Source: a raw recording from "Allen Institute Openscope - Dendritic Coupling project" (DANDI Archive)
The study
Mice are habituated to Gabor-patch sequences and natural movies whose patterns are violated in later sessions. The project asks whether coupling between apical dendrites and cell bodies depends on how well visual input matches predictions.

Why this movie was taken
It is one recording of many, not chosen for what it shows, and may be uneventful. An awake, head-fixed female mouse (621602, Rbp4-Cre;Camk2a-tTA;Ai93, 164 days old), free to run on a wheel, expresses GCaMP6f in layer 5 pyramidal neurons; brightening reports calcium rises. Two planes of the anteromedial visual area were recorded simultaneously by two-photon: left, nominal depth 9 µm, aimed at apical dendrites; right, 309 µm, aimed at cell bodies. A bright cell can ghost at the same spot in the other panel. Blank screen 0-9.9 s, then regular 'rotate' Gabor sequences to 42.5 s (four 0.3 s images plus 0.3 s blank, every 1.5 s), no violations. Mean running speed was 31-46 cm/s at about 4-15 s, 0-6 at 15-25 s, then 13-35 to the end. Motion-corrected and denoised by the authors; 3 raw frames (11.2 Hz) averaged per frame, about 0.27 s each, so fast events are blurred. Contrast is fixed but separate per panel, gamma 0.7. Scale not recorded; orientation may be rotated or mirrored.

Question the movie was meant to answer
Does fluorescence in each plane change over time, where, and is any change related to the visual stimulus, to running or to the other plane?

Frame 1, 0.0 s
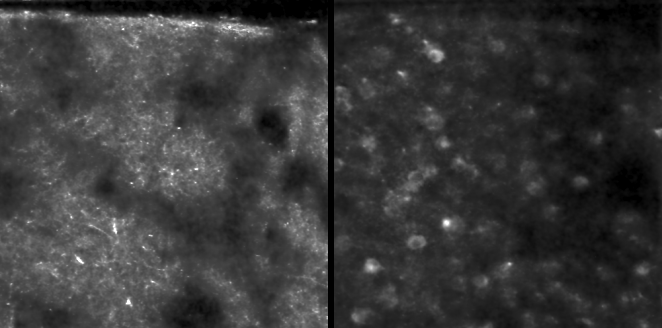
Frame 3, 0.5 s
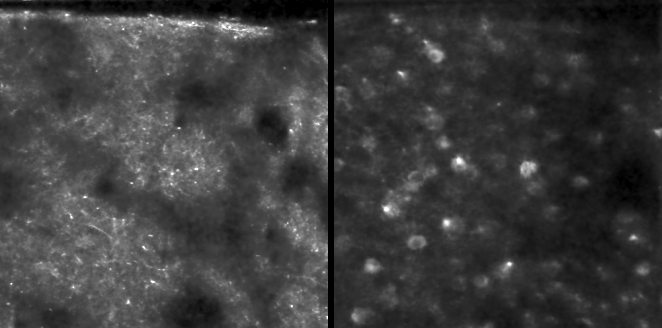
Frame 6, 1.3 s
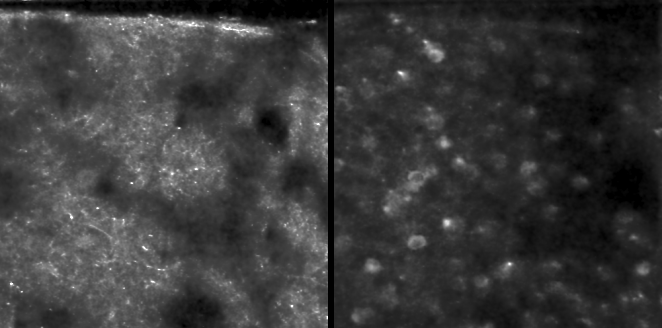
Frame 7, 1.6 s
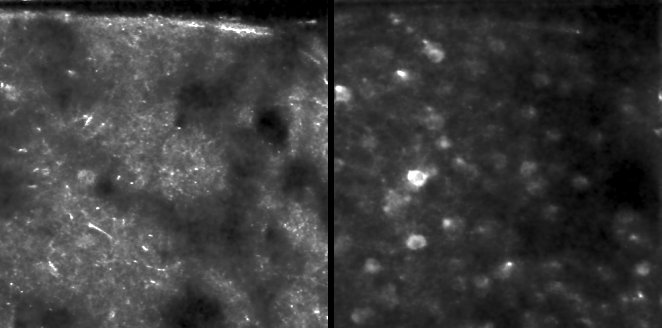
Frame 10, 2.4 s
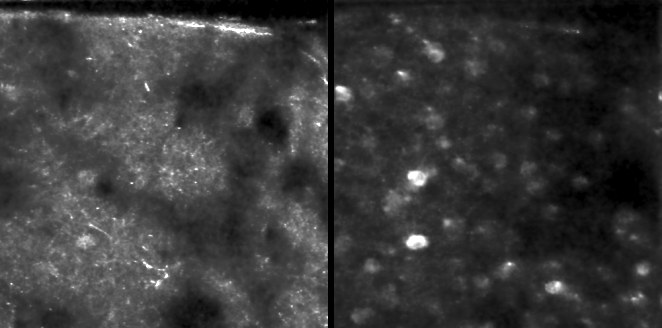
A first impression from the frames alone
Trunk-like spots mostly sit on the same side of their somata, as if the apical dendrites all lean one way. Seen: the edge soma at 2.4 s, the saturated spot at 5.9 s, the lowest row cell at 0.5 and 35.1 s, the cell above the left-hand cell at 31.6 s and the upper ring-shaped soma's process all have the bright spot or process on the left to upper-left of the cell body. The hot-spot soma lower in the plane looks like an exception. Known: apical dendrites run roughly parallel and perpendicular to the pia. Inference: the plane is tilted relative to the pia, which fits the tissue ending along one edge of the superficial plane, so each trunk leaves its soma toward one side. This supports reading the spots as trunk bases. It also predicts that a cell's tuft is displaced from its soma in a common direction, so same-position matches (where ghosts fall) are the wrong place to look for coupling.

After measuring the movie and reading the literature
Off-centre bright spots: no proven common lean
In three cells of this mouse a bright process leaves the cell body, two toward the upper left and one toward the upper right, but over the eight spots that could be scored without knowing their orientation a shared direction was not distinguishable from chance.

The tests this claim needs mostly came out against it. A common lean requires that unselected spots share a direction, that the direction fits the tissue edge, and that tufts lie at one offset from their somata; a z-stack would settle it and is not available.

Layer 5 pyramidal cells send one thick apical dendrite toward the pia, so an oblique plane would show each trunk leaving its soma on one side. Off-centre spots are indeed present. Five of the six named examples point left or upper-left and one, the lowest row cell, lower-left, with angles stable in two more sessions of this mouse. Four spots covary with the neighbouring body at r = 0.72-0.92, the ring process at 0.48.

Direction: with patches randomly rotated and flipped, 7 of 8 usable spots were leftward and 5 of 8 upward, R = 0.57, p = 0.07; adding doubtful ones gave p = 0.33. Automatic pairing stayed below its null. The one significant measure, light around 30 spots, pointed upper-right and is gradient-prone. Other mice gave 5, 1 and 2 usable spots, too few to be controls.

Edge: it is sharp and repeats in this mouse, with an outward normal near 86 deg, but spots do not align with it (p = 0.12). Its cause is untested.

Tuft offset: same-position correlation between planes is strong (z 42) and falls to z 2 after the deep signal is regressed out, as ghosting predicts, though true co-located signal would be removed too. A broad residual halo pooled over sessions was displaced up and left (z 6.4), but not specifically in the main movie, and 662470 showed an upward halo too. My first dendrite-scale test failed its positive control. A rectified version recovered planted offsets and found none at the proposed place in three of three sessions; marginal peaks elsewhere appeared in one of them and in one other mouse.

What the spots are: in 3 of 10 inspected cells a tapered process persists across sessions, two upper-left and one upper-right. In 5 of 10 the spot lies in a broad or ring-shaped body on another day, suggesting a soma pole cut off-centre. The automatic version re-found 3 of those 5 and also counted two process-bearing cells, and selection inflates such growth: 6 of 14 versus 1 of 9 in reverse, 4 of 10 versus 3 of 12. A focus shift is inferred.

I judge mixed poles and dendrites without demonstrated lean most likely (55%), a modest real tilt 20%. Averaging, denoising and clipping could round a pole into a spot. The nearest paper opened, PMC6974354, traces each trunk by z-stack; nothing here is established as new.

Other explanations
1. Real modest tilt with trunks leaning upper-left (about 20%). For: 7 of 8 blinded spots leftward (p = 0.07); 2 of 3 lasting processes at 116-129 deg; a broad superficial correlation halo, deep signal regressed out, displaced in the three pooled sessions (peak z 6.4 at 18 px left, 22 px up; null 4.1). Against: with shuffled cell labels the pooled peak moves to -8,+14 and the main movie peaks at +16,-8 with equal values at the proposed offset and its mirror (2.8, 2.8); 662470, with no edge, also has an upward halo; the rectified dendrite-scale test finds no peak at that offset in 3 of 3 sessions (z -0.5, 1.2, 0.5) although it recovers planted offsets at z 16-39, or z 10 with 25 px scatter. It would miss tufts that do not fire or are wider or sparser than planted.
2. Directional part is chance and choice of examples (about 15% as the whole explanation; also part of the best one). For: tests (a), (d); six examples picked by eye. Against: blinded leftward tendency.
3. Brightness gradient, clipping or off-axis optics (about 10%). For: brighter left side; intensity test points to 50 deg, blinded one to 145 deg. Against: angles stable per cell, different between cells.
4. The edge as a readout of plane tilt: disfavoured, not excluded. Sharp edge and no alignment with spots; a steep boundary, vessel, dura or scan edge is possible. Untested without scale or z-stack.

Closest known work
Nearest opened: PMC6974354 (passages): L5 soma, trunk and tuft of the same cells followed along the trunk in awake mouse V1, with an end-of-session z-stack. Same: L5 GCaMP, soma-tuft coupling. Differs: cells are traced one by one; no population lean in the passages read. PMC10860604 (opened, passages): OpenScope predecessor, soma and dendrite planes from different neurons; no trunk direction in the passages read. Not opened: PMC10192216, PMC4951199 (abstract gives 4.09 um axial resolution at field centre), PMC5440592 (abstract: apical dendrites extend toward the surface). That an oblique plane displaces trunks laterally is textbook geometry, not something found in these papers. Left as new: nothing established; only the size of a possible tilt in this mouse.

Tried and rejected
Dendrite-scale averaging in a check: withdrawn, because its positive control failed (planted offsets gave z of -11 to 0); replaced by the rectified count in a check. First correlogram: peak on the ghost halo. Nearest-soma pairing: rim texture. Spot-centred average: gradients; script stopped on the last movie. Continuation of the ring trunk to (62,20): r = -0.01. Body displacement between sessions: n = 6 and 4, inconclusive. Blinding was imperfect, as I had seen the unrotated images. Processing: denoising, 3-frame averaging, shrinking to 328 px and clipping can merge or round nearby structures and exaggerate compact spots; mean and maximum projections can superpose neighbouring cells. They are unlikely to give cell-specific stable angles, but could turn a soma pole into a spot. Not run: structural z-stack, scale calibration, full recording.

